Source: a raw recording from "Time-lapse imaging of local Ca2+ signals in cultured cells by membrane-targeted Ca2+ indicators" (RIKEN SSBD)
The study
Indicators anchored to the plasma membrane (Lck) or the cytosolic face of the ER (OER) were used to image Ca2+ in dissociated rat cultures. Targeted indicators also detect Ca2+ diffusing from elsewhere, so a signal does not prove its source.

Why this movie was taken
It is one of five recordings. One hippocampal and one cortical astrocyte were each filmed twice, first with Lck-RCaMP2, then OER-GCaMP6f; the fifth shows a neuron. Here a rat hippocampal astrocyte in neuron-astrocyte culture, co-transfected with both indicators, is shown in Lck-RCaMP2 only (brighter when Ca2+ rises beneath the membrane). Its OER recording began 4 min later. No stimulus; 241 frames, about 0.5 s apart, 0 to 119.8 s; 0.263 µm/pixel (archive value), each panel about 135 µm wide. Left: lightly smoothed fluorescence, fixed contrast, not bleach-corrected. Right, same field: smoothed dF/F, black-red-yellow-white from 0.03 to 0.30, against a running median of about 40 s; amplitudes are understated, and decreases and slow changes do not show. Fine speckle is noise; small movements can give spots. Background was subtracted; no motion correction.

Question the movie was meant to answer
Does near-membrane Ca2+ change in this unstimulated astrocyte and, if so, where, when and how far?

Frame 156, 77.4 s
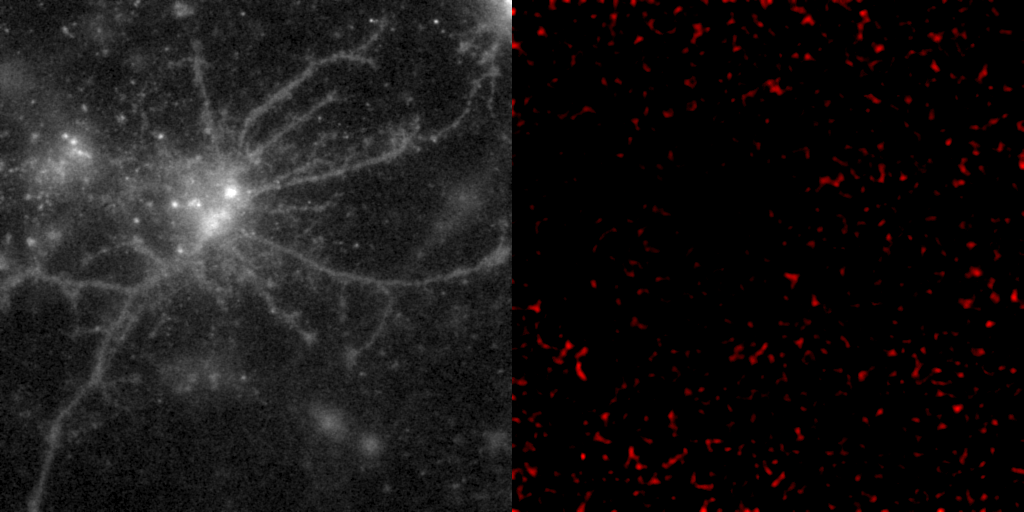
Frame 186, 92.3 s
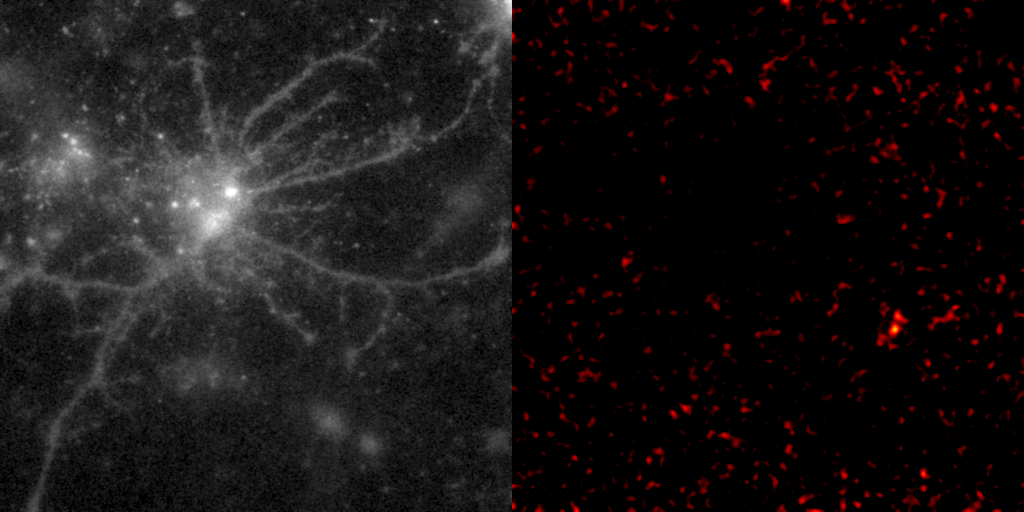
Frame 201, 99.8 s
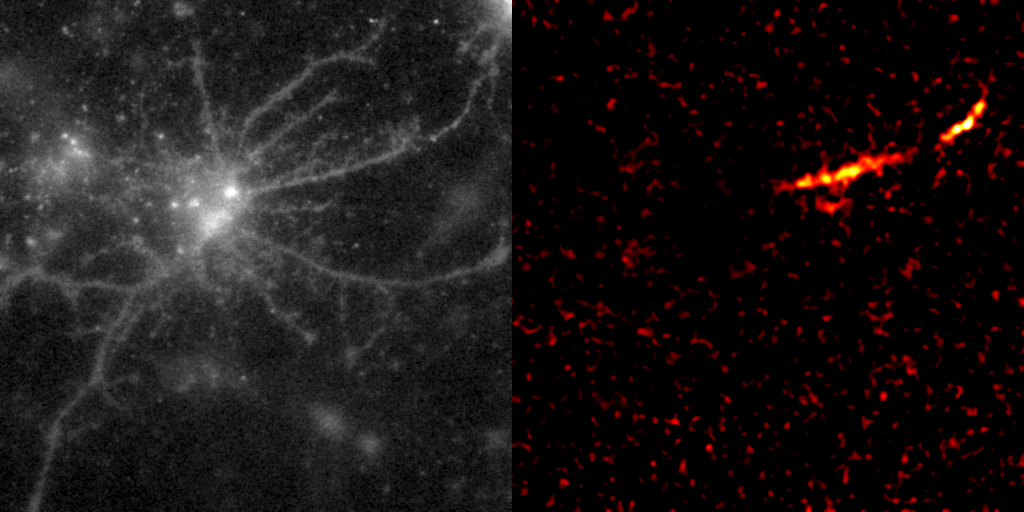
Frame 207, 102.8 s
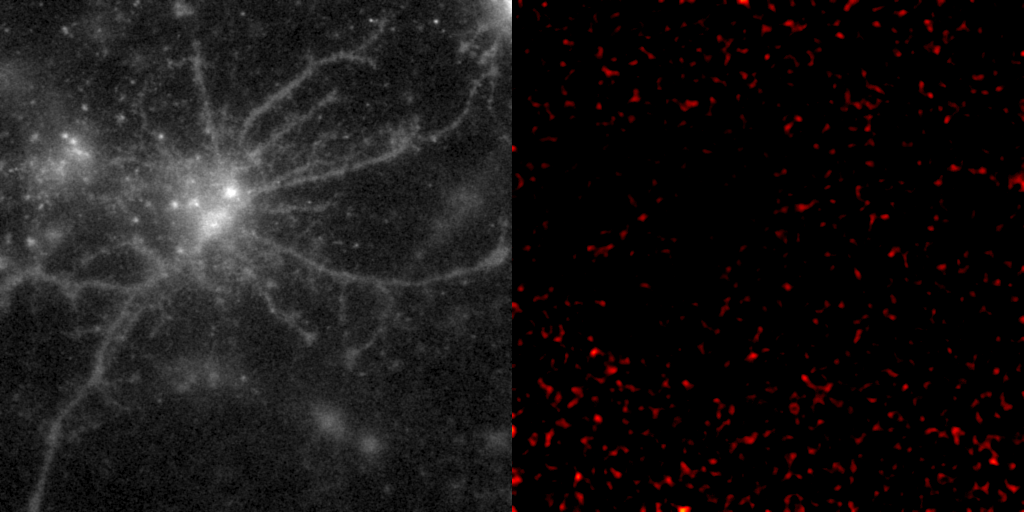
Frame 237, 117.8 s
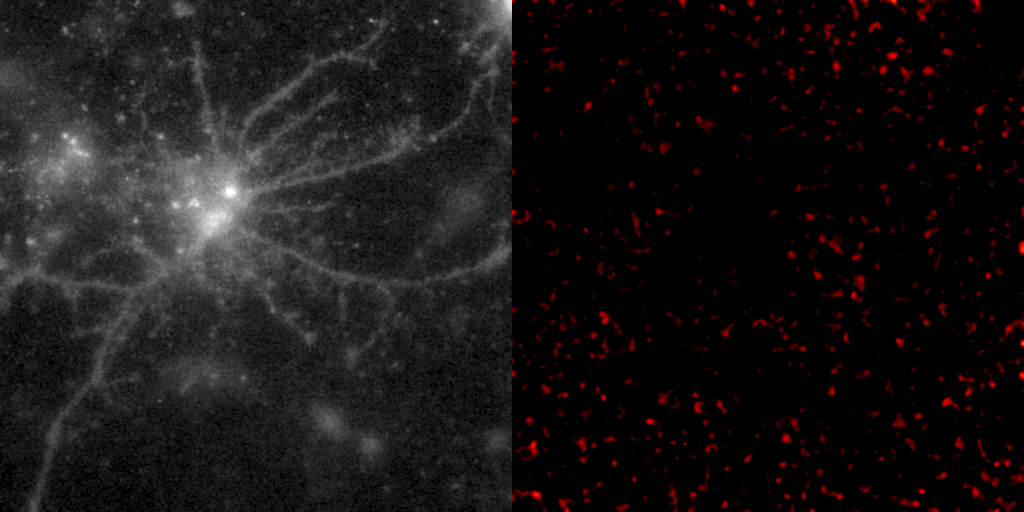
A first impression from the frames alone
Paired Ca2+ events flank a quiet tip that had just fired. Frames: at 98.8 s about 20 µm of the astrocyte's shaft and 16 µm of the neighbour's branch rise within the same 0.5 s. The bushy tip between them stays dark. The tip rose weakly at about 94–96 s, and the neighbour's site flickered until about 98 s. The shaft signal then spreads toward the tip, but the last several micrometres never fill. Inference: a shared trigger, such as a neuronal input crossing both cells, recruits both sides while the tip is briefly refractory. Alternatives are coincidence, a fast unseen link, or the outer segment belonging to the same cell. It is one strong pairing.

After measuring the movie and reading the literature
Paired calcium flashes skip the tip between them
Once in each of two recordings of one cell, a stretch of an astrocyte's branch and a beaded strand about 25 micrometres further along began to brighten in the same half second while the branch tip between them did not, and the second case shows that the tip need not have fired just before.

No blocker, faster recording or membrane tracing exists here, so the cause, the strand's cell identity and any hidden link are untested. What follows is timing in one cell.

One process of this hippocampal astrocyte ends in a bushy tip, and beyond a faint gap lies a thin beaded strand. In frame 199 the shaft (8-25 µm along the traced path) and the strand (50-66 µm) rise sharply in the same 0.5 s frame, at 32-42% dF/F. The tip does not fire: four-frame z 0.5-1.3, where the same masks gave 12.6-15.0 for an earlier tip event. One wider window touched z 3.0, so slight entry at its base is possible. The gap is too noisy to call.

The geometry recurs in the OER movie. At file frame 138 the shaft and the first bead rise together and the tip stays silent. That makes one shaft-strand pair per movie; 1 of 3 shaft/tip events in OER, and in Lck 2 of 4-5 at strict thresholds (including a weaker tip pair in a brighter frame) or 1 of 5-6 at loose ones. The OER bead signal was a one-frame blip; the sustained strand event came 1.5 s later. Taken alone, OER gives p 0.04-0.05, and Lck p 0.004-0.12 by threshold. Other distant sites also paired in both movies, so this contact is not special.

The refractory idea is not supported. In OER the tip was silent about 35 s after its last event, and in Lck a weak tip event was followed 10.5 s later by a full one, though a 4.5 s interval was never sampled. It is simpler to infer that shaft events start in their own zone and fade by 30-37 µm, short of the tip.

What joins shaft and strand is open: a shared input, a fast unseen link or coincidence. A wave at a published culture speed (22.6 µm/s) would take about a second and should light the tip. The strand carries little ER indicator for its membrane signal; it may be a neurite, another cell or an ER-poor branch.

Frame averaging, saturation and movement do not produce this. Widefield projection could make separate structures look joined, and 0.5 s frames hide order.

The nearest paper opened (PMC11062919) shows local transmitter raising activity in neighbouring astrocytes, partly through Cx43, without a visible crossing wave. What is left as new is only same-frame pairing around a tip that does not fire: two examples, one cell.

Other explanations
(1) Coincidence (about 25%) or general synchrony not specific to this contact (overlaps with a common input). For coincidence: Lck distant same-frame pairs are at chance (7 vs 5.7, p 0.33). For general synchrony: OER has a mild excess (4 vs 1.1, p 0.024), and a coarse screen of 557 distant site pairs found 3 paired in both movies against 0.10 expected. These are 2 distinct relations, because two tiles share one site: tip with the lower-right process end (Lck 40, OER 66), and two sites on the left/lower processes. None is the shaft-strand pair, which the coarse tiles missed, so that screen fails its positive control. Spread between the left/lower sites was not ruled out.

(2) Fast hidden link through the tip, by gap junction or as one cell (about 20%). For: a faint Lck bridge; in OER strand activity moved inward (60-72, then 56-59 µm) 1-1.5 s before the tip fired. Against: no tip calcium in 2 of 2 shaft pairs; at 22.6 µm/s 25 µm needs about 1.1 s. Gap calcium cannot be excluded.

(3) The strand is a neurite or another cell's process: thin, beaded, OER contrast about 0.002-0.02 against 0.03-0.07 in the shaft at similar Lck contrast. This does not decide cell identity and would fit neuronal input.

(4) Movement, focus, light or display artefact (under 3%): checks. Widefield projection and spatial smoothing could make separate structures look aligned or touching, but not time two limited rises together. The 0.5 s frames do hide order within a frame.

(5) Refractory tip (about 7%): see best explanation.

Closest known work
Nearest opened: PMC11062919 (passages). Local GABA or glutamate uncaging on one cortical astrocyte raises Ca2+ activity in neighbours, partly through Cx43; propagative events stay within single cells, with no visible wavefront across the population. Same: linked local events without a visible wave. Differs: slice and in vivo, evoked, slower. Left as new: only same-frame pairing around a tip that does not fire, 2 examples in 1 cell.

PMC5640625 (opened in passages): intercellular waves in cultured rat astrocytes, 22.6 µm/s proximal (gap junctions, attributed to a non-Ca2+ signal), 9.3 µm/s distal (ATP). Differs: mechanical stimulus, spreading waves.

PMC4632942 (opened in passages): spontaneous subcellular domains at hotspots in vivo; tetrodotoxin reduces their size. No such pairing in the passages read.

PMC6726244 (opened in passages): model of Ca2+ in fine processes; background on local, propagating and intercellular signals.

PMC11649242 (not opened; abstract): spatial threshold for spread within an astrocyte.

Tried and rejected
Refractory tip: OER tip silent about 35 s after its last event. Drift, focus, brightness, saturation, frame averaging: checks. Raw count of large Lck events (same-frame p 0.005): inflated by threshold splitting; the distance-limited test gave p 0.33. Frame 190 as an independent strong pair: bright frame, falls below threshold 4.5-5 after correction. Gap silence as evidence: its positive control fails. Pair-specific significance: the coarse screen misses this pair and finds others. Cell identity from OER: inconclusive.

